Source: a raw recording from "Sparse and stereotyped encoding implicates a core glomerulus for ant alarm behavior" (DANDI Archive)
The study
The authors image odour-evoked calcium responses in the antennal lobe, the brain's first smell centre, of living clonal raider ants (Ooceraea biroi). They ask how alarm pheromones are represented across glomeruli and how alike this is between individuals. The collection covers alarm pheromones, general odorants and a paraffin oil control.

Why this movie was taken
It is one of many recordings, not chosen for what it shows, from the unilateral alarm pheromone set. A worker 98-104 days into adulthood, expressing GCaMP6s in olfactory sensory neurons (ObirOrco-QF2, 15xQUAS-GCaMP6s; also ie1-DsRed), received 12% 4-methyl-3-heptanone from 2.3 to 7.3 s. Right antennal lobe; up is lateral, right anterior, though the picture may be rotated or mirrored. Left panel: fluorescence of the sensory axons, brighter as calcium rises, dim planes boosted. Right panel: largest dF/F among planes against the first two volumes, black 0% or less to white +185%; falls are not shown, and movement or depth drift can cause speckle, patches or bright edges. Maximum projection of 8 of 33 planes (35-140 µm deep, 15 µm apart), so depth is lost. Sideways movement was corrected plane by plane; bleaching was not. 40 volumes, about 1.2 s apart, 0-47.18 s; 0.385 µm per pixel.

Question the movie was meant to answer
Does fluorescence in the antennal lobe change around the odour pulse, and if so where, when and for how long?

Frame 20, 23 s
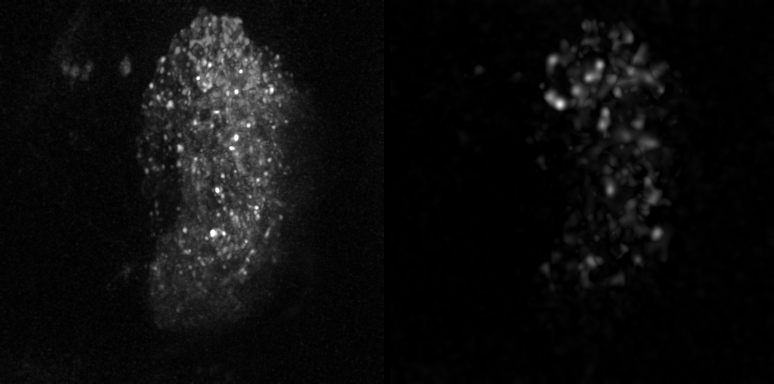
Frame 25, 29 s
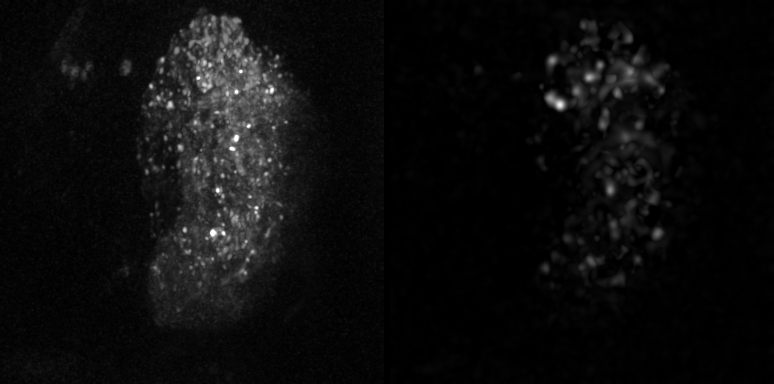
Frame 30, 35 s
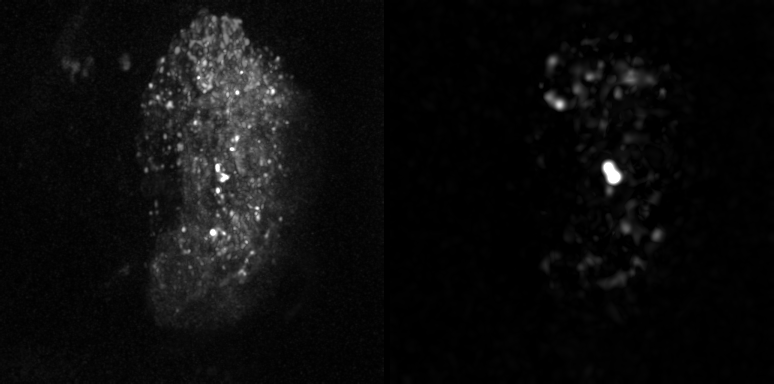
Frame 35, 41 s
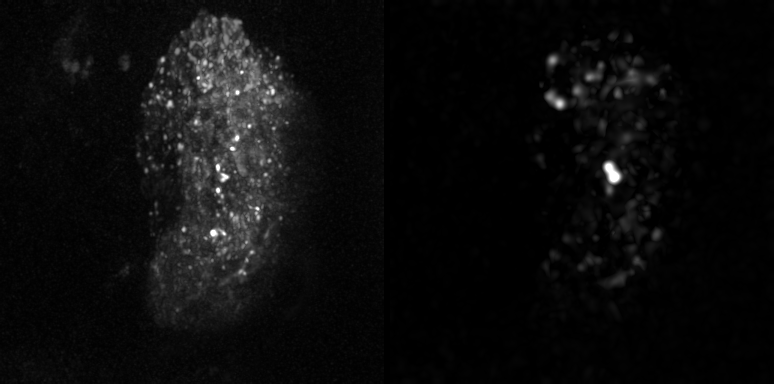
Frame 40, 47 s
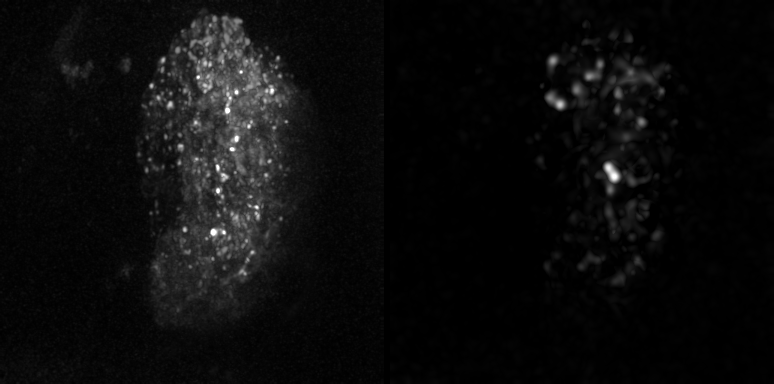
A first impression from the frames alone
Strong, very late and prolonged calcium surge in one small cluster of olfactory axon terminals. The frames show a faint oblong patch at 30-31 s that brightens at 33 s, clips by 34 s and stays high to the end. A small chain of puncta brightens at the same place in the fluorescence. The spot a few micrometres away stays nearly flat, which works as a local control against depth drift. The surge is the largest signal in the movie but begins about 23 s after the pulse ended. The more lateral clump fades first, so the two clumps may be different axons or different compartments. A burst shared by neurons with one receptor, a single hyperactive or dying axon, or a stray odour are all possible (inference).

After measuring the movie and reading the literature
Late lone flare in an ant's smell centre
In one of three recordings of a living ant, a spot less than 10 micrometres across in its smell centre flared about 22 seconds after an alarm-odour puff ended and stayed bright to the end; other late flares at other spots suggest that unprompted activity of smell-neuron endings is likelier than a special alarm response, but no odour-free recording was available to test this.

Olfactory sensory axons end in the glomeruli of the ant's antennal lobe. Here a worker received an alarm odour from 2.3 to 7.3 s, and the first reader noted one small mid-lobe cluster that lit up only at about 30 s.

The test that matters most, an odour-free or paraffin oil recording, was not available, so the cause is untested. The event itself is there. Two clumps about 5 um apart, with a weaker third spot, stay flat for 25 volumes, rise from frame 26 and are near maximal by frame 30. Both are still bright at the end, though the strongly lit area has halved. The peak is clipped. The claim that the lateral clump fades first fails: the two panels disagree.

Could the processing have made it? The movie is a maximum projection of 8 of 33 planes, boosted and clipped. It hides depth and height, and a structure entering a sampled plane cannot be formally excluded. A small depth step falls at frames 29-30, late in the rise. But the surge starts before it, the ring is flat, centroids hold still and the local pattern stays correlated at 0.96-0.97. Excerpting is not an issue: all 40 volumes are shown.

It does not recur at the site in 2 of 2 other recordings of this ant, with moderate matching. Late isolated rises at other sites occur in 4 of 5 other movies, 11 in all; 5 coincide with large local pattern changes, leaving 6 in 4 movies. Late falls temper this: 8 strict rises against 3 falls in the five 47-s movies, but 12 against 9 and 20 against 24 at looser thresholds. The earlier, cleaner count was binned wrongly.

The likeliest reading, at about even odds, is unprompted activity in one small glomerulus or part of it. The chief rival is a delayed effect of odour or apparatus: 5 of 8 late strict rises fall in frames 26-31, at different sites, though noticed afterwards and in two ants. One axon versus one receptor class cannot be told.

The source paper could not be opened. The group's follow-up averages frames 9-14 and selects glomeruli responding in at least two trials, so would pass over such an event. The nearest known result is spontaneous sensory-neuron calcium in pupae of this species (abstract only). What remains as new is modest: one well-documented late flare in adult sensory axons.

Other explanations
1. Delayed odour- or apparatus-timed response (about 25%). For: 5 of 8 late strict rises in the 47-s movies fall in frames 26-31 (6 of 26 testable frames), and 5 of the 6 not at a large local pattern change. By my binomial arithmetic p is about 0.02 and 0.003, but the window was chosen afterwards and the events come from only two ants. A weak +50% patch overlaps the lower clump at frames 8-9, just after odour off. Against: no response at this site in 2 of 2 other recordings of the ant; the clustered events are at different sites; the record lists no event near 30 s. Needs odour-free trials; not available.
2. One hyperactive or injured axon, or laser or surgery load (about 10%). For: slow, incomplete fading. Against: partial recovery, three bright spots. Needs single planes and later trials of known order.
3. Stray odour, airflow or antennal contact exciting one receptor class (about 8%). Not testable here.
4. Depth drift or a bright structure entering a sampled plane (about 6%). For: small depth step at frames 29-30; 5 of 11 comparable events elsewhere do coincide with local pattern changes. Against: onset at frame 26 before the step, flat ring, stable centroids, annulus correlation 0.96-0.97. Needs all 33 planes or the DsRed channel; not available.
5. Splice or display artefact (about 1%). Gradual over 4-5 volumes, both panels.

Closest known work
Nearest: PMC13733831 (opened; only the abstract is available): spontaneous calcium transients in olfactory sensory neurons of Ooceraea biroi PUPAE with GCaMP6s, longer events by mid-metamorphosis, synchronous rhythmic ones near eclosion. Same species, cell type and indicator; differs in stage. What is left as new is at most a late, tens-of-seconds episode in ADULT axon endings, one event here.
PMC11265976 (opened passages): same lab, line and imaging in adults; one case of slower decline (3-hexanone in PGb, old ants); no isolated late flare found.
PMC5960692 (opened passages): Drosophila sensory axons have on, off and prolonged post-odour responses within a 20-s recording; most return to baseline. Differs: no new onset 22 s later in the passages read.
PMC2841603 (opened passages): carpenter ant projection neurons, some maxima several hundred ms after odour end; cites honeybee work on spontaneous co-activity minutes after an odour. Differs in cell type and delay.
PMC8270923 (opened passages): Xenopus sensory axons scarcely show distinct spontaneous events; a contrast.

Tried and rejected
- Drift as sole cause: ring, centroids, annulus correlation; not supported for this event, but 5 of 11 late events elsewhere coincide with large local pattern changes, including the 0.75% movie's at frames 22 and 37.
- Backwards-played control: my first count binned reversed frame numbers and showed no late falls. Rebinned in real time there are 3 strict falls vs 8 rises, then 9 vs 12 and 24 vs 20 at looser thresholds. It is therefore only weak support. In the loose counts this one surge is counted up to 3 times.
- The 0.75% movie's frame-30 event ends at that movie's depth step at frame 36, so its end is not interpretable.
- Recurrence at the site: none in 2 of 2, with moderate matching.
- Different axons from different fading: panels disagree and clip.
- Counting axons: three local maxima in a projection; not countable.

